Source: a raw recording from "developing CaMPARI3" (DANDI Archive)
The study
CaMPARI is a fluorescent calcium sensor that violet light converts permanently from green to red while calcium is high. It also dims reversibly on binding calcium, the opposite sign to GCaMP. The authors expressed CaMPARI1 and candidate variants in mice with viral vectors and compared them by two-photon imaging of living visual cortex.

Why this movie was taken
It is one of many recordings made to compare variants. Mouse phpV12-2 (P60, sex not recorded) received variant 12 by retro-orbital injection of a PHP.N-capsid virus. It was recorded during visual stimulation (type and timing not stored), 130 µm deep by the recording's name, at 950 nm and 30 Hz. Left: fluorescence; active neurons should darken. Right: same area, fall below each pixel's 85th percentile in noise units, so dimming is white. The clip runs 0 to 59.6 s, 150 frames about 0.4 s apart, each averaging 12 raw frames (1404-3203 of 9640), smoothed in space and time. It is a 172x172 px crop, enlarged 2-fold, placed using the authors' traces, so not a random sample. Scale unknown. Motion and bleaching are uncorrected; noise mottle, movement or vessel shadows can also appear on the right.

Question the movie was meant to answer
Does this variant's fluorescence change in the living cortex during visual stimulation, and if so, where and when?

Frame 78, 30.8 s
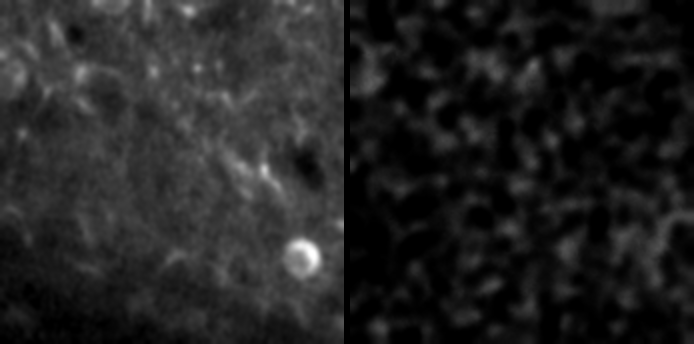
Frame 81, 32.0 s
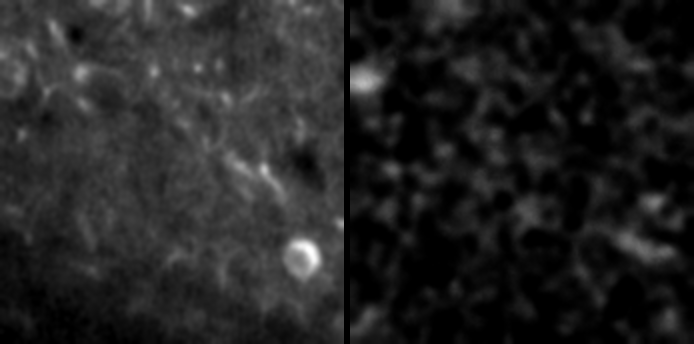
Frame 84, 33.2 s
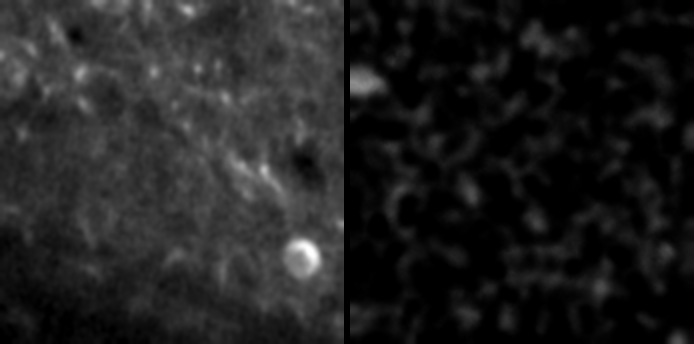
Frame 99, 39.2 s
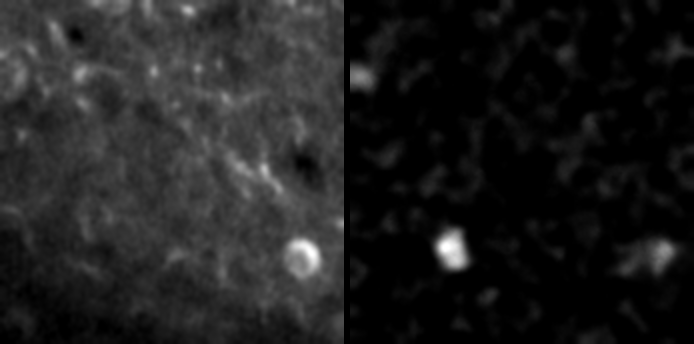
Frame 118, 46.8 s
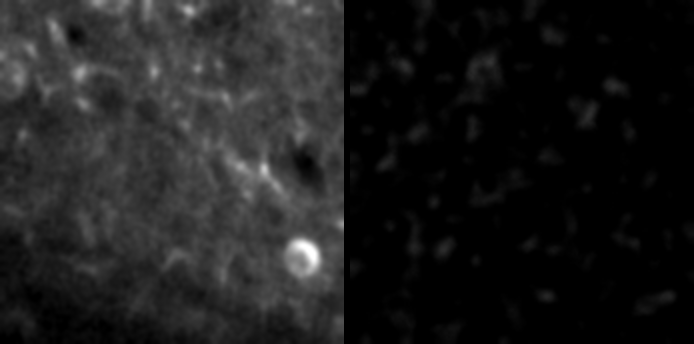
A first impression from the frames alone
A nearly invisible cell gives the deepest, most isolated reversible dimming, with a hold and then an abrupt release. Seen: a soma-sized patch is absent at 37.2 s and strong at 38.8 and 39.2 s (about 10% deep in earlier notes). It is weaker and tapered at 40.8 s and nearly gone at 42.4 s, while the felt stays almost unchanged. The baseline image shows only a dark disc with faint bordering strands. Earlier notes give partial easing, a hold to about 42 s, then loss within about 1.2 s. Inference: a strong burst followed by weaker or renewed spiking and then fast clearance. The plateau is not a simple exponential, so firing rather than sensor off-rate may set its length. A cell chosen by resting brightness would be missed, which matters for a sensor that dims when active.

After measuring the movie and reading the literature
A barely visible neuron briefly darkens once
One barely labelled cell in the visual cortex of a living mouse darkened by about 9% for about four seconds and then recovered, an ordinary calcium response for this sensor, although what triggered it could not be shown.

What triggered this event is not shown. Stimulus times are not stored, the clip is too short to test recurrence, and the substitute test, locking to an 8 s cycle at this spot, was negative (p = 0.25; 0.65 without the event).

What is seen is one event in one cell. CaMPARI dims when it binds calcium. A soma-sized patch falls 9.0% below its surroundings at frames 99-100, against noise of 0.95%; none of 871 same-shaped placements elsewhere falls more than 2.7% on the 4-frame mean. Tissue moves at most 0.04 pixel sideways and there is no unusual brightening beside the patch. The dimming forms a ring, as expected for cytoplasmic sensor around a nucleus. Resting brightness is only about 2.5% above the annulus. The clip was selected for a clear dip, so this gives no rate; smoothing blurs its edges but cannot create it.

The observation needs correction. Two other cells have minima at frame 99. The spot also dips weakly at 9.2 s with a matching map. Hold and abrupt release are not established: one smooth event fits within noise (p = 0.18) and two events are not preferred.

A calcium rise in a faintly labelled cell, probably a neuron, is the best reading (0.85). A small focus change is not excluded: fine structure elsewhere matched the mean slightly less well than usual (2nd percentile). A visual trigger is about even (0.50). For it, two of six movies have a strongest whole-field period of 8.0 s, and the top-left cell here cycles at 7.9 s (p = 0.011). A related study used 4 s gratings, 4 or 8 s of grey, eight directions and five repeats; with 4 s of grey this lasts 320 s, close to this recording's 321 s. Against it, this movie's whole field does not peak at 8 s, this spot responds strongly in only one of seven presumed cycles, and the top-left cell is not lower in that cycle's predicted window. A narrowly tuned cell or a spontaneous burst would both look like this.

Nothing is unusual for the sensor: the nearest paper opened, PMC9871923, reports median V1 responses of 7-10%. Bright cells show similar 3-4 s dips in two of five other movies; no comparably faint cell does. The warning about brightness-based selection rests on one cell that the authors' traces probably include. It is an ordinary response, with variant 12 and one faint responder as the only new details.

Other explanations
1. Spontaneous firing unrelated to the screen (0.35). For: 1 strong event in 7 cycles, no 8 s locking at the spot. Against: trough phase near that of the top-left cell; duration near 4 s. Neither is decisive.
2. Burst plus renewed firing, the first reader's reading (0.25, compatible with either trigger). For: shoulder at 40.4-41.6 s, late residuals up to 1.5%. Against: p = 0.18 and BIC favour one event. Untested at 30 Hz.
3. Focus change or vessel shadow (0.08). For: two other cells dip at frame 99; fine-structure match to the mean image outside the patch is in the 2nd percentile and residual in the 90th during the event, a small change within the range of other windows (0.9753 vs 0.9744-0.9777). Against: sharpness and contrast are unremarkable (16th percentile), and the change is confined to one ring. No z-stack, so not excluded.
4. Noise or display scaling (<0.01): a check.
5. Non-neuronal cell, e.g. astrocyte (0.07): cell type was not tested.

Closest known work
Nearest, PMC9871923 (opened): CaMPARI1 vs CaMPARI2 in mouse V1, 950 nm, 512x512, 30 Hz. Same: reversible green dimming of single V1 neurons during 4 s gratings, median peak response -0.105 (CaMPARI1) and -0.072 (CaMPARI2); Figure 4A's caption describes example traces (figure not viewable). Different: other constructs, local injection, semi-automatic segmentation; no statement on near-invisible responders in the passages read. Left as new: only variant 12 and one faint responder.
PMC6202339 (opened): CaMPARI1 purified-protein k_off 0.29 per s (about 3.4 s). My loose one-event fit decays in about 1.6 s; that paper says rates in neurons differ from purified protein, so no conclusion on variant 12.
PMC10570384 (opened): CaMPARI photoconversion in freely moving mice, PHP.N CaMPARI2 virus; no dim-cell result in the passages read.
PMC7815594 (abstract only): negative deviations can be lost by non-negative analysis; different claim.

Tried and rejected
Registration: no shift above 0.04 px, trace unchanged. Two-event and square-pulse fits: neither beats one event. Monte Carlo on misfit: p = 0.18. 8 s locking at the event spot: p = 0.25, and 0.65 without the event; at the bright cell p = 0.34 and 0.59. Whole-field folding of this movie: inconclusive. Focus proxies: small change, not outside other windows. The first dip search missed the bright-cell dips of rec_15979255, because its noise estimate included drift; a check detrended first.
Could processing have made it? The excerpt and crop were chosen for a clear dip, so depth and presence are selected and give no rate. Averaging 12 frames plus 0.40 s smoothing blurs onset and release and can create or hide a shoulder, but cannot create a 9% local dip. The event is measured in the left panel, not the baseline-subtracted right one. Not testable here: 30 Hz traces, full 9640 frames, stimulus times, z-stack.

